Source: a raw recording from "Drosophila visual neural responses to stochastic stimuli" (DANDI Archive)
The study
The authors image neurons of the motion-detection circuit in the optic lobe of living fruit flies during visual stimulation. They change ion channel expression in single cell types to ask how the timing of inputs to the direction-selective T4 and T5 cells bears on speed tuning. Mi1 is an excitatory medulla input to T4.

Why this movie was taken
It is one of many recordings, made to measure Mi1 responses in flies with or without the manipulation; it was not chosen for what it shows and may be uneventful. This female fly expresses the bacterial sodium channel NaChBac in Mi1; other files are controls without it. One two-photon panel (930 nm excitation) shows ArcLight, a voltage indicator that dims slightly on depolarisation; brighter grey means more fluorescence. The 195 frames cover 0 to 59.69 s, each averaging 4 raw frames (13 Hz stated rate; the series header says 3 Hz, taken to be an error), which blurs fast signals. Fixed contrast, gamma 0.8, light smoothing, 2x enlarged; no bleaching correction. Stored frames appear already motion-corrected, so jumps or black margins may occur. Stimulus identity and times, scale and orientation are not recorded. Voltage signals may be too small to see; horizontal stripes or uniform flicker are probably stray stimulus light.

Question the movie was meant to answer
How does the membrane voltage of Mi1 neurons expressing NaChBac vary over time during visual stimulation, and does it differ from controls?

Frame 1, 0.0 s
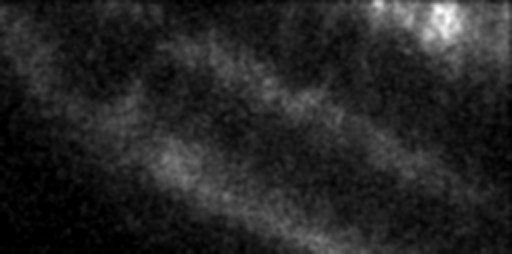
Mi1 neurons repeat once per visual column across the fly's medulla, carrying brightness signals inward to T4. In other work, Mi1 depolarises when light increases, because L1 releases less inhibitory glutamate; Mi1 then excites T4 dendrites in layer M10 with acetylcholine, largely through graded voltage changes rather than large spikes. T4 compares inputs with different delays, so Mi1's time course should help set which speeds T4 prefers. NaChBac, which opens on depolarisation and inactivates slowly, could amplify or prolong Mi1 responses; the recording tests this by reading membrane voltage from ArcLight.

The ArcLight-bearing membrane concentrates in two roughly parallel bands separated by dimmer neuropil, as expected where neighbouring Mi1 arbors line up in layers. Mi1 normally branches in M1, M5 and M9–10, so these are probably two of those levels, though with no recorded orientation I cannot say which. The patchiness along the bands may reflect individual columns, but none is resolved cleanly. The much brighter, rounded cluster beyond one band could be cell bodies in the medulla cortex, or another densely labelled region.

Mi1's voltage state is unknown here: one frame mixes indicator abundance with voltage, so brighter membrane is not necessarily more hyperpolarised, and NaChBac's effect cannot be judged.

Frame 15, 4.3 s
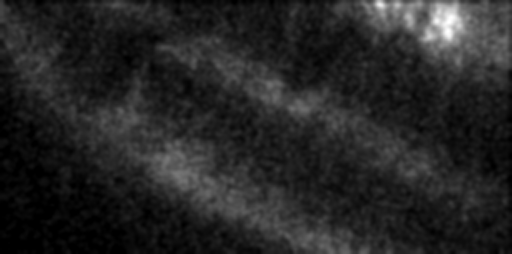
The Mi1 arbors show no voltage change that stands out in these first 4.3 s: both layers stay within a few percent of a constant ArcLight brightness, and the small patches that brighten or fade along them do not persist from frame to frame, as expected from photon noise. A large, sustained depolarisation shared by many columns, one conceivable effect of NaChBac, might have dimmed a whole layer, and none does. Graded responses of a few percent, or columns responding out of step, could still be hidden, especially with each frame averaging about 0.3 s.

A labelled process rises from one layer as a spur, and averaged over these frames a thin thread continues from its tip to the tapered end of the other layer. It is therefore a real neurite, probably an Mi1 axon, which runs through the medulla's depth and links its layered arbors. Several more thin fibres, running much the same way, cross the gap between the other layer and the bright cluster, as expected of a cell type that repeats once per column.

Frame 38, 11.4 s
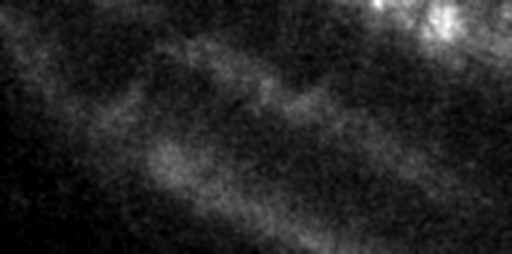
Both Mi1 layers dim slightly near the end of this interval, the first change that outlasts frame-to-frame flicker: from about 10 s the neurite-bearing layer loses roughly 5% of its ArcLight brightness and the other about 3%, and both are still low at 11.4 s. Dimming is the direction expected of depolarisation, and in other neurons NaChBac commonly produces plateau-like depolarisations longer than 100 ms (PMC12487611). Here, though, the dim neuropil between the layers fades by a similar fraction, the bright cluster does not, and the brain is displaced from 9.8 s. A small shift of the focal plane or a change in light reaching the deeper tissue is therefore the simpler reading, with a shared depolarisation not excluded.

The bright cluster's edge also changes from 9.8 s, which fits the same displacement. The neurite between the layers does not fade: its thread to the other layer is among the clearest at 10.2–11.1 s, and its blunter look at 11.4 s is no larger than photon noise.

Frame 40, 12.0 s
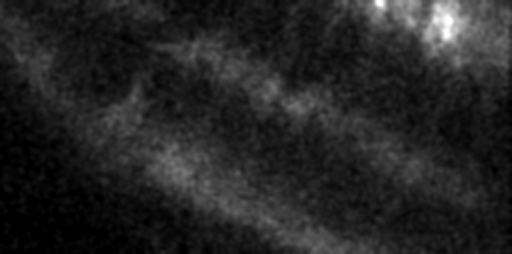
Both Mi1 layers stay slightly dim through these 0.6 s, the neurite-bearing layer by about 5% and the other by about 3% compared with the seconds before 9.5 s. The dimming therefore lasts about 2 s rather than one frame. It does not deepen, and the neuropil between the layers remains reduced too while the bright cluster does not, so it is hard to tell a shared depolarisation from a change in focus or excitation. The brain is still displaced up to 12.0 s, which favours focus.

The neurite's tip looks pointed at 12.0 s and blunter at 11.4–11.7 s, and a fine process stands out at the end of the other layer at 12.0 s. These differences are no larger than photon noise would give for so faint a fibre, so they do not show growth, voltage or focus. The three frames together still contain the thread between the layers. The bright cluster's edge does shift by more than noise across this period, as expected if the brain has moved.

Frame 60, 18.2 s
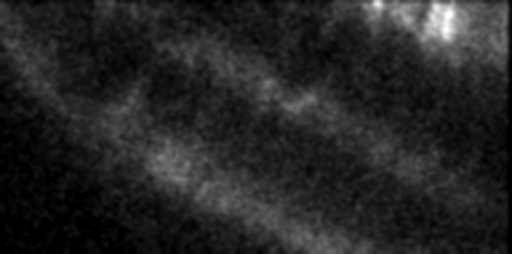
The Mi1 layers recover from their slight dimming, at different rates: the neurite-bearing layer is back near its earlier brightness by about 14–15 s, while the other stays about 2–3% low to 18.2 s. A voltage change common to all Mi1 arbors should have ended in both together, so this mismatch favours focus or illumination. The neuropil between the nearer layer and the bright cluster also stays dim. Nothing here looks like a large depolarisation held across columns, but small graded or brief responses would stay hidden.

The thread between the layers is at its clearest at 13.8–14.2 s, when the neurite can be followed from the spur to the tapered end of the other layer. It is weak in single frames at other times, yet the interval's average contains it at its usual contrast. It is probably an Mi1 axon joining two arbor levels, lying in the focal plane throughout and only intermittently above noise.

The brain is displaced again: an empty margin along one edge lasts from 12.9 to 17.2 s, so small local brightness changes are poor evidence of voltage.

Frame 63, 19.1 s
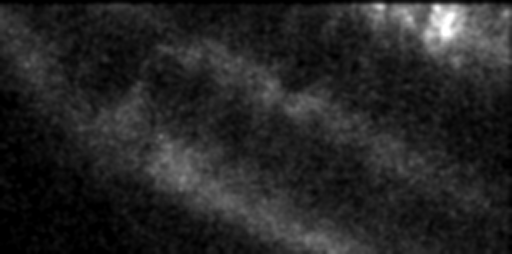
The Mi1 arbors show no new shared voltage response: neither layer dims further in any frame from 18.2 to 19.1 s, so nothing here looks like a large depolarisation across many columns lasting a few tenths of a second. Smaller graded signals remain hidden.

The thread from the neurite toward the other layer is hard to see at 18.2 and 18.5 s and clear at 18.8 and 19.1 s, on the same path as at 14.2 s. Its return on that path strengthens the reading of an Mi1 axon joining two arbor levels. Changes of this size are what photon noise gives for a faint, fixed fibre, so neither regrowth nor a shift of focus is needed to explain them. The same holds for the small spot on the bright cluster's edge, which looks sharper at 18.8 s. Motion-correction margins, on one edge from 18.2 s and on another at 19.1 s, do show that the brain is moving slightly in the plane.

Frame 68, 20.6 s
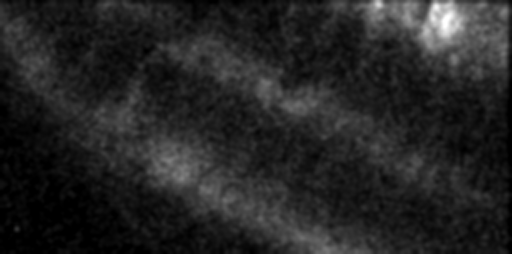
The Mi1 arbors still show no shared voltage response: across consecutive frames from 19.1 to 20.6 s, both layers vary by only a percent or two. The neurite-bearing layer looks patchier at 20.6 s, but its mean brightness is within that scatter, so I would not call it depolarisation.

The neurite remains the informative structure. Its link to the other layer is hard to follow in single frames from 19.4 to 20.3 s, then at 20.6 s it can be traced almost continuously, curving onto that layer's end. Averaged over these frames the link has its usual strength, so an Mi1 axon joining two arbor levels is more likely still, with its gaps due to photon noise rather than to the fibre leaving the focal plane. Another labelled neurite cannot be excluded.

The brain is still shifting slightly in the plane, because the motion-correction margin moves from one edge to another. The small spot beside the bright cluster, faint at 19.4 s and clearer at 20.6 s, varies no more than noise and says nothing about voltage.

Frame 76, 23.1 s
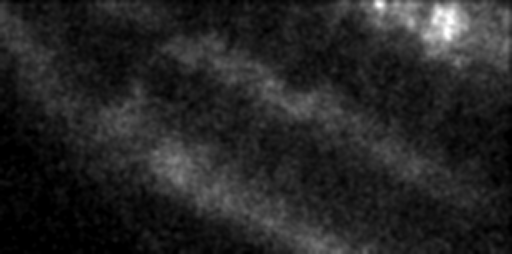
The Mi1 arbors again show no shared voltage response between 20.6 and 23.1 s: both layers hold their brightness to within about 2%. The patchy look of the neurite-bearing layer at 20.6 s is gone at 20.9 s and came without a drop in its mean, so it was noise. A brief response within single frames cannot be strictly excluded, but nothing supports one.

The presumed Mi1 axon seems to lose its link to the other layer after 20.6 s, yet the frames taken together still show it at its usual strength, joining the spur to the tapered end. The fibre therefore neither breaks nor leaves the focal plane; it is simply close to the noise in one frame. The small spot beside the bright cluster, blurred at 21.5 s and clear from 21.8 s, behaves in the same way, so neither structure's flicker should be read as voltage.

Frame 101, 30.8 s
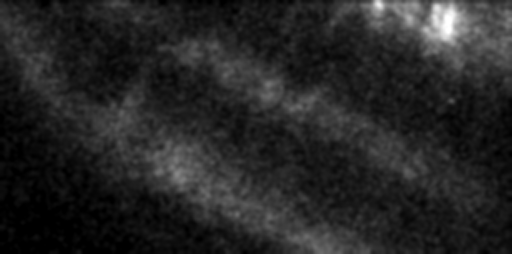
The Mi1 arbors show no shared voltage response between 23.1 and 30.8 s: both layers keep their ArcLight pattern and stay within about 2–3% of a steady level. The neurite-bearing layer is, if anything, slightly brighter around 28–30 s, so there is no slow decline of the kind that bleaching or a gradual depolarisation would cause. Responses of a percent or so, or shorter than a frame, could still be missed.

The presumed Mi1 axon looks pointed in some frames and blunter in others, but over these eight seconds its link to the tapered end of the other layer is steady, and several parallel fibres cross the next gap toward the bright cluster. Such a set of shafts running across the layers is what repeated columnar axons should look like. The tiny bright point in the dark neuropil at 30.8 s lasts a single frame and is probably detector noise, not a neuron becoming active.

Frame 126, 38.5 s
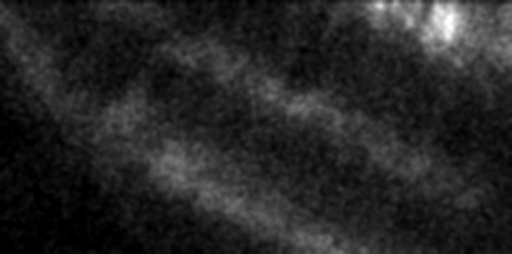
The neurite-bearing Mi1 layer dims by about 2–3% from 31.4 to 33.2 s and recovers by about 34 s, while the other layer falls by only about 1% on average. This outlasts frame-to-frame flicker, but a margin opens along one edge at 31.4–32.6 s, and along another at 32.3 s, so the brain is displaced at the same time. A small change of focus is therefore the simpler reading, although a modest depolarisation confined to one arbor level cannot be excluded. From 34 to 38.5 s both layers are steady, which gives no support to a slow depolarisation building up under NaChBac. A steady shift already present before recording would not show as a change.

The presumed Mi1 axon is traced most clearly at 32.0 s, when a thin thread reaches the other layer's tapered end, and looks blunt at 38.5 s; both are within noise around a constant link. The streaks in the dark neuropil between the bright cluster and the nearer layer are real: several persist through the interval as thin parallel fibres. The tiny bright point of 30.8 s never returns, supporting detector noise.

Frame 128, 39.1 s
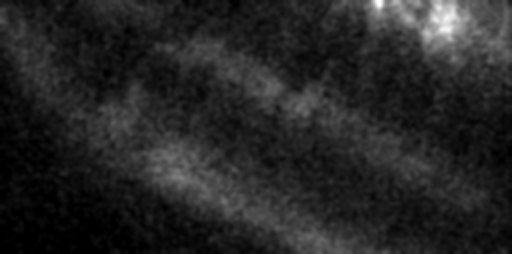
The Mi1 arbors show no shared voltage response from 38.5 to 39.1 s. Both layers look slightly softer at 39.1 s, but their mean brightness stays within about 2%, so this is noise rather than depolarisation.

Several thin neurites seem to come and go. The presumed Mi1 axon looks blunt at 38.5 s, is traced at 38.8 s by a thread curving to the other layer's tapered end, and is a pointed spur again at 39.1 s. Averaged over the three frames it has its usual contrast, so the fibre is present throughout and only its visibility fluctuates. The short process extending from the bright cluster at 38.8 s, and the projection facing it at 39.1 s, lie in a gap that real fibres cross, but single frames are too noisy to join them. The curved rim in the cluster at 39.1 s is likewise a one-frame feature no larger than noise, so it is not evidence for a membrane-outlined cell body.

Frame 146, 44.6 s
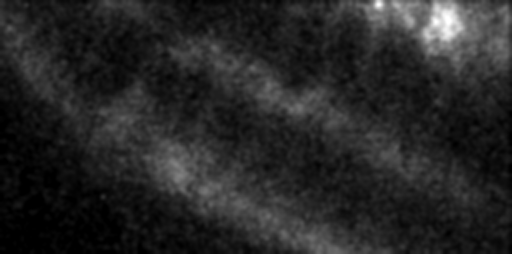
The Mi1 arbors show no dimming from 39.1 to 44.6 s. Both layers instead brighten very slightly, by 1–2%, together with the dim neuropil around them, so the softness at 39.1 s was not the start of a depolarisation. Brightening could in principle mean hyperpolarisation, but a change this small, shared by neuropil with little labelled membrane, more probably reflects focus or illumination. It also argues against bleaching hiding a response. Briefer events, or responses of a percent or so, remain possible.

The presumed Mi1 axon looks pointed from 40.0 to 43.7 s and blunter at 44.6 s, but over the whole interval it still joins the two layers, if a little more faintly than before. I cannot follow a real change in it from frame to frame.

The short projection on the bright cluster's edge at 40.9 and 42.8 s lies where a persistent fibre crosses toward the nearer layer, so it is probably the start of that fibre.

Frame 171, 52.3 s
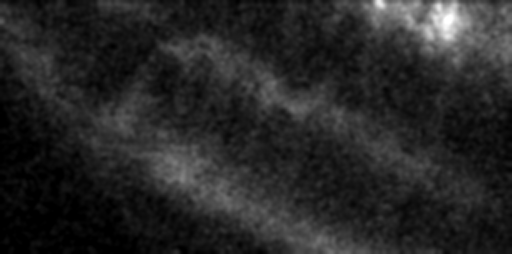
The Mi1 arbors brighten slowly from 44.6 to 52.3 s, by about 3–5% by 51–52 s in the layer nearer the bright cluster and by about 2–3% in the neurite-bearing layer. For ArcLight, brighter is the direction of hyperpolarisation, and NaChBac has been reported to hyperpolarise resting neurons as well as to prolong depolarisation (PMC12487611). The bright cluster and the dim neuropil brighten too, however, so a slow drift of focus or excitation is the simpler reading. There is no dimming that would indicate a shared depolarisation.

The presumed Mi1 axon varies from blunt at 49.8 s to a fine thread at 51.1 s and 52.3 s, but its average link to the other layer does not change, so these are noise around a fixed fibre.

The streak between the bright cluster and the nearer layer, seen at 47.1, 51.1 and 52.3 s, is also present in the average of the whole interval, with others alongside it. These are real fibres, probably Mi1 shafts.

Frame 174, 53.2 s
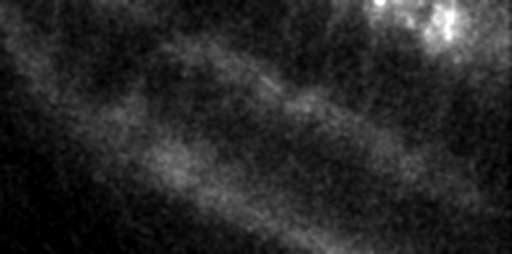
The Mi1 arbors stay at their slightly raised brightness from 52.3 to 53.2 s: neither layer dims in these consecutive frames, which argues against a large common depolarisation lasting a few tenths of a second. The dim neuropil and the bright cluster are raised as well, so the higher level is not specific to the arbors. Small graded responses remain hidden.

The streak between the bright cluster and the nearer layer is most traceable at 52.9 s and weaker at 53.2 s, when one or two others cross the same gap roughly alongside it. The fibres are real, and their parallel course suits Mi1's one-per-column arrangement. Shafts crossing from a third arbor level would look like this, as would cell-body fibres, so they do not by themselves settle what the cluster is.

The presumed Mi1 axon shows a short tip at 52.6 s, looks shorter at 52.9 s and can be followed faintly at 53.2 s. Variation of this size is photon noise and gives no evidence of movement through focus.

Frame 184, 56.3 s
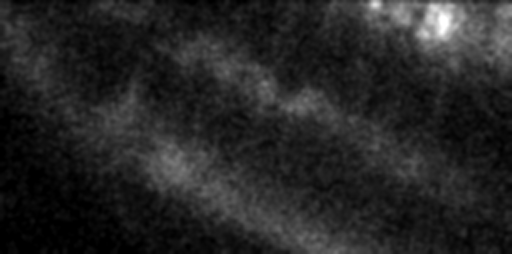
Both Mi1 layers dim in this interval, by more than flicker: the layer nearer the bright cluster falls about 4% and perhaps more between 54.8 and 56.0 s, and the neurite-bearing layer about 3–4% from 53.5 s, with its lowest frame at 55.7 s. This is the direction of depolarisation, and it is shared by the two arbor levels. But the bright cluster and the dim neuropil lose brightness as well, and the brain is disturbed at about the same time: at 56.3 s the cluster and the nearer layer jump sideways together while the other layer barely moves, as expected of a brief jerk during the scan. Movement or a change in excitation is therefore the likelier cause. A small shared depolarisation, with or without help from NaChBac, is not excluded.

The presumed Mi1 axon is clearest at 54.5–54.8 s and weaker at 55.7 s, within noise around a constant link. The fibres between the cluster and the nearer layer also persist in the average. The changed shape of the cluster's brightest part at 56.3 s follows from the jump, not from voltage.

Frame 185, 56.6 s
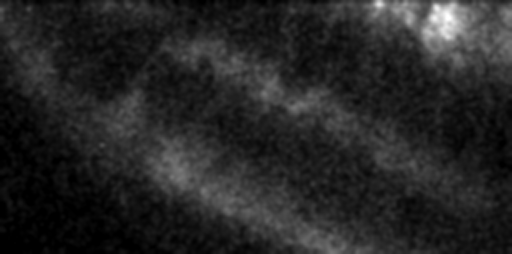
The Mi1 arbors give no sign of a further depolarisation from 56.3 to 56.6 s: both layers are if anything about 3–4% brighter in the second frame, close to the single-frame scatter, as the brain returns from its sideways jump at 56.3 s. Two frames cannot separate that return from a voltage change, and small graded responses remain hidden.

The presumed Mi1 axon is traceable across most of the gap at 56.6 s, as a thin thread from the spur's tip to the tapered end of the other layer; at 56.3 s mainly the spur was visible. A fibre cannot grow that far in 0.3 s, and for so faint a process photon noise is enough to hide it in one frame and show it in the next.

The bright cluster changes at the same time because it moves back into place. The small rounded rim on its flank at 56.6 s is a single-frame feature within noise, so it adds nothing to the case for cell bodies. The cluster's bright patches line up in a row parallel to the two layers, which suits another arbor level better.

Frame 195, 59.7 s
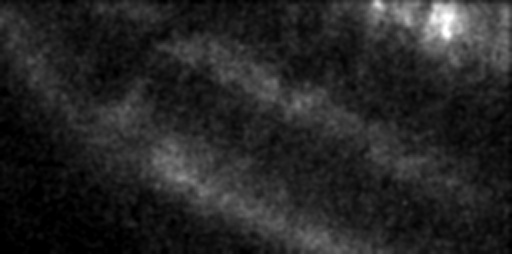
The Mi1 arbors end the recording without a clear shared response: from 56.6 to 59.7 s the layer nearer the bright cluster loses about 4–5% of its ArcLight brightness, mostly after 57.5 s, while the neurite-bearing layer hardly changes. The nearer layer only returns to about the level it had before its slow brightening, and nearby dim neuropil ends slightly lower too, so drift of focus or excitation explains it at least as well as depolarisation confined to one arbor level. A large depolarisation held across many columns never appears. That does not show that NaChBac is inactive: small graded, brief or unsynchronised responses could be hidden, and a steady shift in resting voltage would need control flies to detect.

The presumed Mi1 axon looks blunt at 57.5 s, curves faintly toward the other layer at 58.2 s and keeps a short tip at 59.7 s, but over these frames its link is as strong as ever: a fixed fibre near the noise limit.

The bright cluster again shows no lasting rim, and fibres still run from it to the nearer layer, so a third arbor level is likelier than cell bodies.

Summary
Mi1 neurons repeat once per visual column and carry brightness signals through the medulla to T4. In other work they depolarise to light increments with graded voltage changes (PMC6823504), and their dendrites lie in M1 and M5 (PMC7655108), with output in M9–10. NaChBac could prolong depolarisation, but it can also hyperpolarise resting neurons, and in fly Kenyon cells it lowers excitability (PMC12487611). Here, ArcLight-bearing Mi1 membrane forms two arbor layers plus a brighter region that is probably a third. Both layers kept their pattern for 59.7 s, without net bleaching, but their brightness was not constant. Both dimmed by about 3–5% at 10–13.5 s; the neurite-bearing layer dimmed again by 2–3% at 31.4–33.2 s; both rose slowly to about 52–54 s, by up to about 5% in the nearer layer, then fell by 3–4% around 54–56 s, and the nearer layer by a further 4–5% by the end. Most of these changes were shared with dim neuropil or coincided with brain displacement. A thin fibre linked the two layers throughout, and several parallel fibres crossed to the bright region.

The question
This movie does not answer how Mi1 voltage varies, and only limits it. No large depolarisation shared across columns and held for a second or more occurred; changes above about 2% held that long would have shown. The slow 3–5% changes are small enough to be ArcLight signals, but neuropil with little labelled membrane shares most of them and the brain moved at 9.8–17.2, 31.4–32.6 and 56.3 s, so focus or excitation is the simpler cause. Faster flicker shared by the two layers appears only between parts scanned at the same moment and includes the dim neuropil, which fits stray light or excitation noise better than Mi1 voltage. In an earlier Mi1 ArcLight study the light flickered at 120 Hz, and responses were recovered only by alignment to that stimulus (PMC6823504). If similar flicker was used here, averaging over 0.3 s would erase the response. The difference from controls cannot be judged: control recordings in the same dataset differ in plane and brightness, and their arbor brightness varies by a similar or larger amount. A steady NaChBac-induced shift would look like unchanged brightness.

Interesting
1. The two arbor levels dim together at 10–13.5 s and again at 54–56 s. Movement or excitation is the likely cause (moderately sure); a small common depolarisation is possible. A voltage-insensitive reference fluorophore in Mi1, with stimulus times, would decide.

2. A thin fibre joins the two layers along one path, about a third brighter than its surroundings in every ten-second stretch. Its apparent breaks are no larger than photon noise, so they need neither regrowth nor focus shifts (fairly sure). It is probably an Mi1 axon, because other fibres run much the same way across the next gap; another labelled neurite is possible. Single-cell labelling with a z-stack would test this, and would allow voltage to be compared between arbors of one cell.

3. The bright region probably holds a third arbor level rather than cell bodies (moderately sure): its patches line up parallel to the layers, fibres link it to the nearer one, and two other NaChBac flies show a third bright band in the same place. Rim-like outlines at 39.1 and 56.6 s were single-frame noise. A nuclear marker and a neuropil counterstain would settle it.

